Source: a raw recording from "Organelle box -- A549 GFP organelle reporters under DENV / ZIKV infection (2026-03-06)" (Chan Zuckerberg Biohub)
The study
Live A549 human lung adenocarcinoma cells, each well carrying one GFP-tagged organelle marker, were imaged in 3D every 6 h on a spinning-disk confocal in two uninfected wells, one Dengue well and one Zika well. The collection allows organelles and cell shape to be compared across conditions.

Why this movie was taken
It is one of 9 fields from the Zika well (D2) for TOMM70, a mitochondrial outer membrane marker; it was not chosen for what it shows. Left panel: TOMM70-GFP, a maximum projection that may not span the whole cell depth, shown with gamma 0.7; the brightest parts can saturate. Right panel: label-free phase of the same field, one plane. Scale 0.353 µm per pixel. Four frames, at 0, 6, 12 and 18 h after the first; filming began a few hours after virus was added, and the dose is not given. No channel reports which cells are infected. Cells can move, divide or detach unseen between frames. Bleaching, drift and focus are not corrected. Fields of one well may overlap and are not independent replicates.

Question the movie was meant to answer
Do the mitochondrial network and the shape, number or position of the cells change over 18 h in the Zika well, and if so how?

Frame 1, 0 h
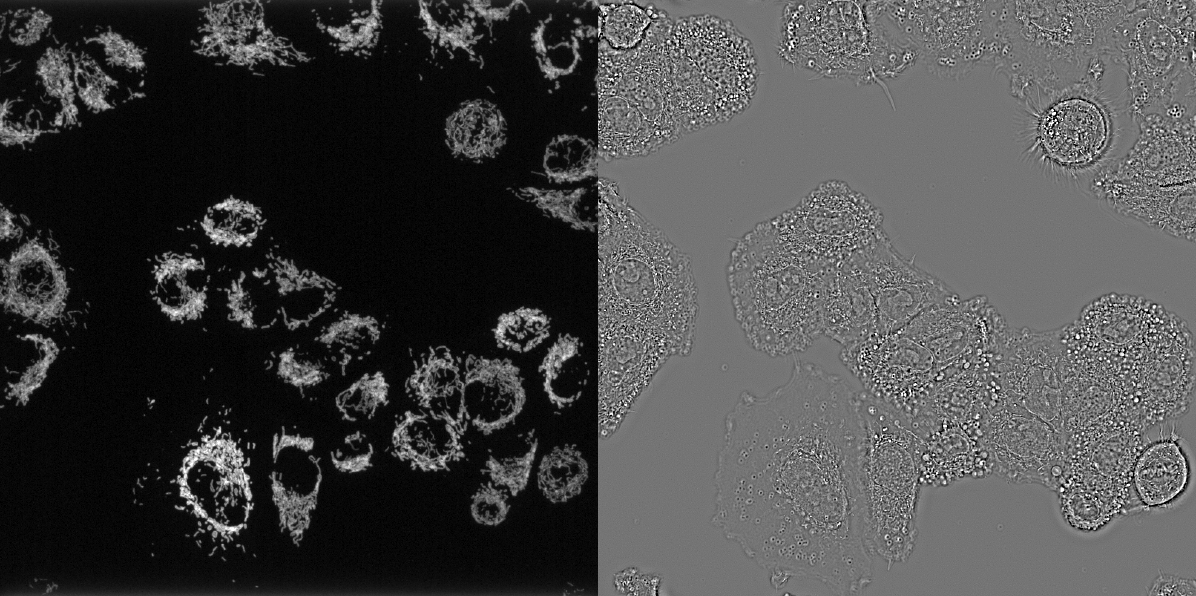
These A549 lung epithelial cells grow as flat, adherent islands with bare substrate between them, and TOMM70-GFP outlines their mitochondria. TOMM70 is an outer-membrane receptor that helps import proteins made in the cytosol, and in other work it also supports antiviral signalling through MAVS [PMC7583919]. Mitochondria normally move along microtubules and balance fusion against fission, so their layout reflects both energy demand and stress. Zika replicates on remodelled ER, which contacts mitochondria. Other studies report elongation or fragmentation depending on cell type [PMC7785723], so either outcome is possible here.

A few hours after virus addition, the cells look well spread and mostly intact. Their mitochondria crowd around dark nuclei, often heaped on one side, as short rods and tubules that are partly joined. The large, thinly spread cell below the central island differs: a dense perinuclear ring gives way to separate rods and small rounded pieces toward its edge. Two cells have fully rounded up. The one at the right edge of the lower island has a bar of chromosomes across its middle, so it is in mitosis; the one near the upper island keeps retraction fibres and is probably mitotic too. Both still hold thin tubules throughout the body, so mitosis has not broken the network into grains here. Many cells also contain refractile granules, perhaps lipid droplets or vesicles. Since infection is unlabelled and cells already vary, none of these features can yet be attributed to Zika.

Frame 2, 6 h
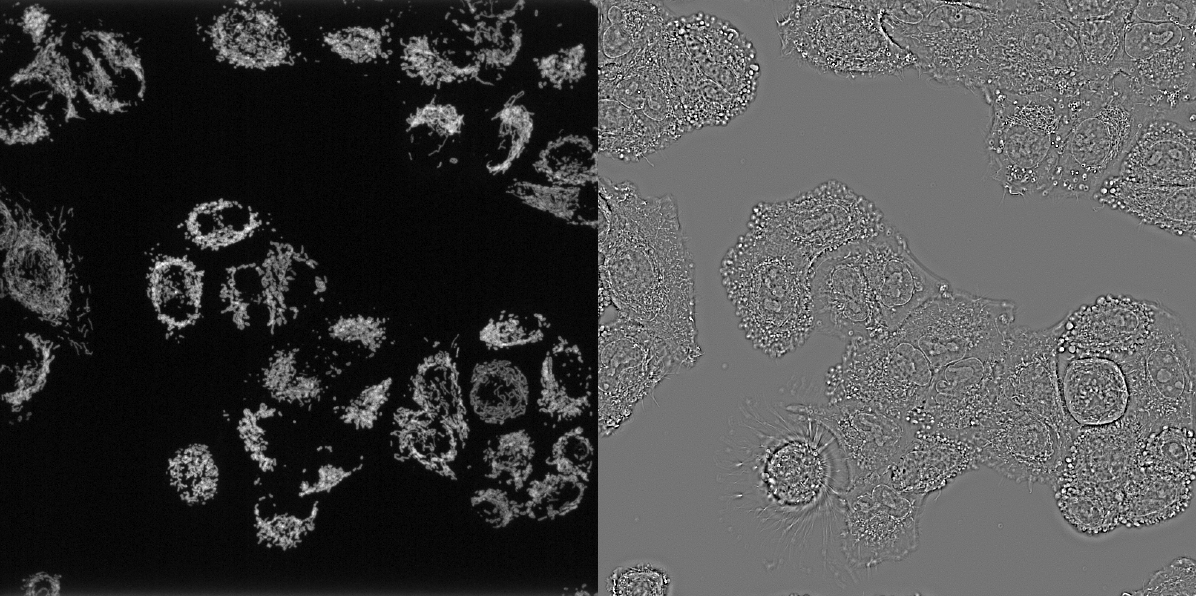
Cell division is the clearest activity over these six hours. The rounded cell near the upper island has been replaced by two similar, spread neighbours, which supports the earlier mitosis reading, and both already carry long tubules. The dividing cell at the right edge of the lower island has also given way to flat cells with an extra mitochondrial cluster. The narrow cell below the central island probably divided unseen, since two cells now lie where it was.

The large flat cell has pulled in to a ball anchored by retraction fibres, which suggests mitosis, though early detachment fits as well. Its short, scattered mitochondria do not decide this: mitosis usually promotes Drp1-driven fission [PMC8595210], but this cell already held separate pieces. A second cell, within the lower island, has rounded and shows no clear nuclear outline, so it is probably mitotic, yet its mitochondria remain thin tubules.

Fragmentation has begun in places. At the border of the upper island, long, spread tubules have given way to short rods packed round the cell body, and cells in the middle of the central island hold stubbier mitochondria. Other cells stay tubular, and the field as a whole is hardly less connected than before. Fission, swelling or focus could explain the local change, and Zika cannot be singled out.

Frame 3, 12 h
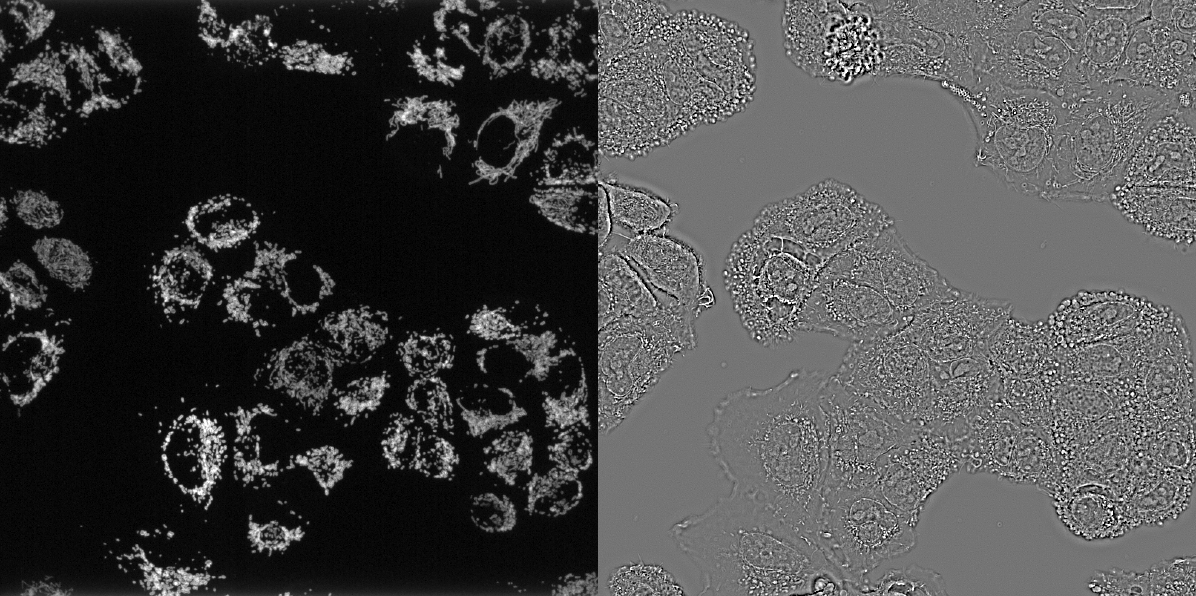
Mitochondrial networks are now breaking into short pieces in many cells, while division continues. Between the central and lower islands, two tubular masses have become about four clusters of short rods, and the upper-left island and the cells below the central island show short, separate pieces too. Across the field, the share of mitochondrial area in long connected stretches has fallen from 68% to 59%. Division may explain the extra clusters, but the rounded cells seen earlier kept their tubules, so stress-induced fission, swelling or poor fusion fits the short rods better. The two daughters near the upper island keep long tubules, so fragmentation is not universal.

The ball below the central island has been replaced by two broad, thin cells, so it was in mitosis rather than detaching; their mitochondria remain separate. The rounded cell in the lower island has likewise given way to flat cells. At the left edge, the large flat cell with long tubules has been replaced by compact, smooth-edged cells packed with fine mitochondria, probably recently divided daughters.

Two changes suggest damage. A dark, blebbed mass over patchy mitochondria now stands where the upper-island cell had earlier exchanged tubules for short rods, so that cell is probably dying. The left cell of the central island has gained clear compartments around its nucleus, possibly vacuoles or an engulfed neighbour, and a thin crescent flanks a nucleus at the bottom of the lower island. Zika causes ER-derived vacuoles in other cells [PMC6971992], but nothing here identifies their origin.

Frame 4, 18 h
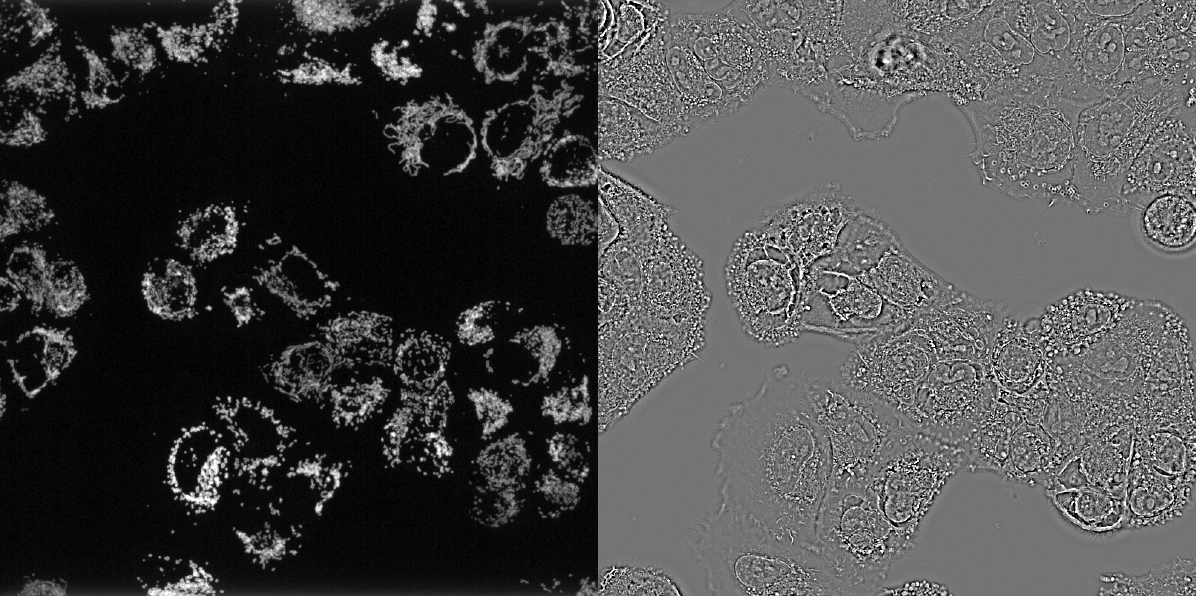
The clear compartments around nuclei are now the strongest change. At 12 h they were prominent mainly in the left cell of the central island; now its neighbours have them too, clear pockets ring a nucleus between the central and lower islands, and crescents flank several nuclei at the bottom of the lower island. Appearance in several cells favours swelling vacuoles over one engulfed neighbour. In one central cell, mitochondria have shrunk to a small cluster beside these spaces, probably displaced or lost. Zika swells ER into large vacuoles in other cell types [PMC6971992], which fits, but no ER or infection marker confirms it.

The short rods between the central and lower islands remain separate 6 h later, and long connected stretches now make up only 49% of mitochondrial area across the field. Elsewhere, networks usually re-fuse by the end of cytokinesis [PMC8595210], and the two daughters near the upper island still keep long, looping tubules after their own division. Mitosis alone therefore explains the short rods poorly, and lasting fission, swelling or poor fusion is more likely.

Meanwhile the compact left-edge cells have flattened, supporting recent division, and a cell at the right edge has rounded, probably entering mitosis; its mitochondria are scattered short grains, unlike the tubules of the cells that rounded earlier. Advancing cells have joined the two upper islands, while the dark mass there persists, smaller.

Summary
These A549 cells kept dividing as adherent islands while mitochondria in many of them lost long connections. At 0 h, TOMM70 marked mostly perinuclear rods and partly joined tubules, though the large flat cell already had separate pieces at its edge. Division dominated the early movie: by 6 h a rounded cell near the upper island had given way to two spread neighbours, and by 12 h the large flat cell, rounded at 6 h, had become two thin cells. Local shortening was visible at 6 h, became widespread by 12 h and persisted at 18 h. Mitosis usually fragments mitochondria only briefly, and several rounded cells here kept tubules, so lasting fission, weak fusion or swelling is more likely. The two daughters near the upper island kept long tubules, so the change was uneven. At 12 h a dark, blebbed mass stood where an upper cell had earlier exchanged tubules for short rods, probably a death, and clear compartments were prominent around one central nucleus; by 18 h several cells had them. Zika-driven ER swelling, known from other cells [PMC6971992], could explain the compartments, but the ER and infection are unlabelled.

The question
The movie answers partly. The share of mitochondrial area in long connected stretches fell from 69% to 49% over 18 h, mostly after 6 h. It fell by 20 and 7 percentage points in two other fields of the Zika well, but by only 1 to 5 in three uninfected fields, where crowding also joins neighbouring networks. Shape changed through reversible mitotic rounding and later perinuclear vacuole-like spaces, clearest at 18 h. Cell number rose locally through division, with one probable death, but unseen events and cells crossing the edges prevent a net count. Most islands held position, although advancing cells joined the two upper islands by 18 h. The comparison makes a Zika effect plausible, but there is one Zika well, the fields are not independent, and no infection marker ties the changes to infected cells.

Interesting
First, the clear compartments appeared in neighbouring central cells and in a lower-island group. Similar ones occur in two other fields of the Zika well, whereas none were evident at 18 h in three uninfected fields. Local viral spread, shared ancestry or a stress common to the well could explain this. I am confident that they increased, but unsure of their origin. Live ER and endolysosome markers, followed by envelope or NS3 staining and mock controls, would test this.

Second, one vacuolated central cell had only a small mitochondrial cluster left beside its nucleus at 18 h. Vacuoles may displace mitochondria, or mitophagy or loss of TOMM70 signal may remove them from view. The association is clear in this cell, but its cause is uncertain. Full-depth imaging with a matrix marker and a mitophagy reporter would separate these.

Third, two families of daughters differed. The upper pair came from a rounded cell with tubules and kept long tubules through 18 h; the large flat cell had separate peripheral mitochondria before division, and its probable daughters kept short pieces. Division itself therefore does not set the outcome; a low-fusion state may be inherited, or infection may differ between the families. This is tentative, because it rests on two lineages sampled every 6 h. Imaging every few minutes, with photoactivatable fusion assays and Drp1 inhibition in infected and mock cells, would test it.

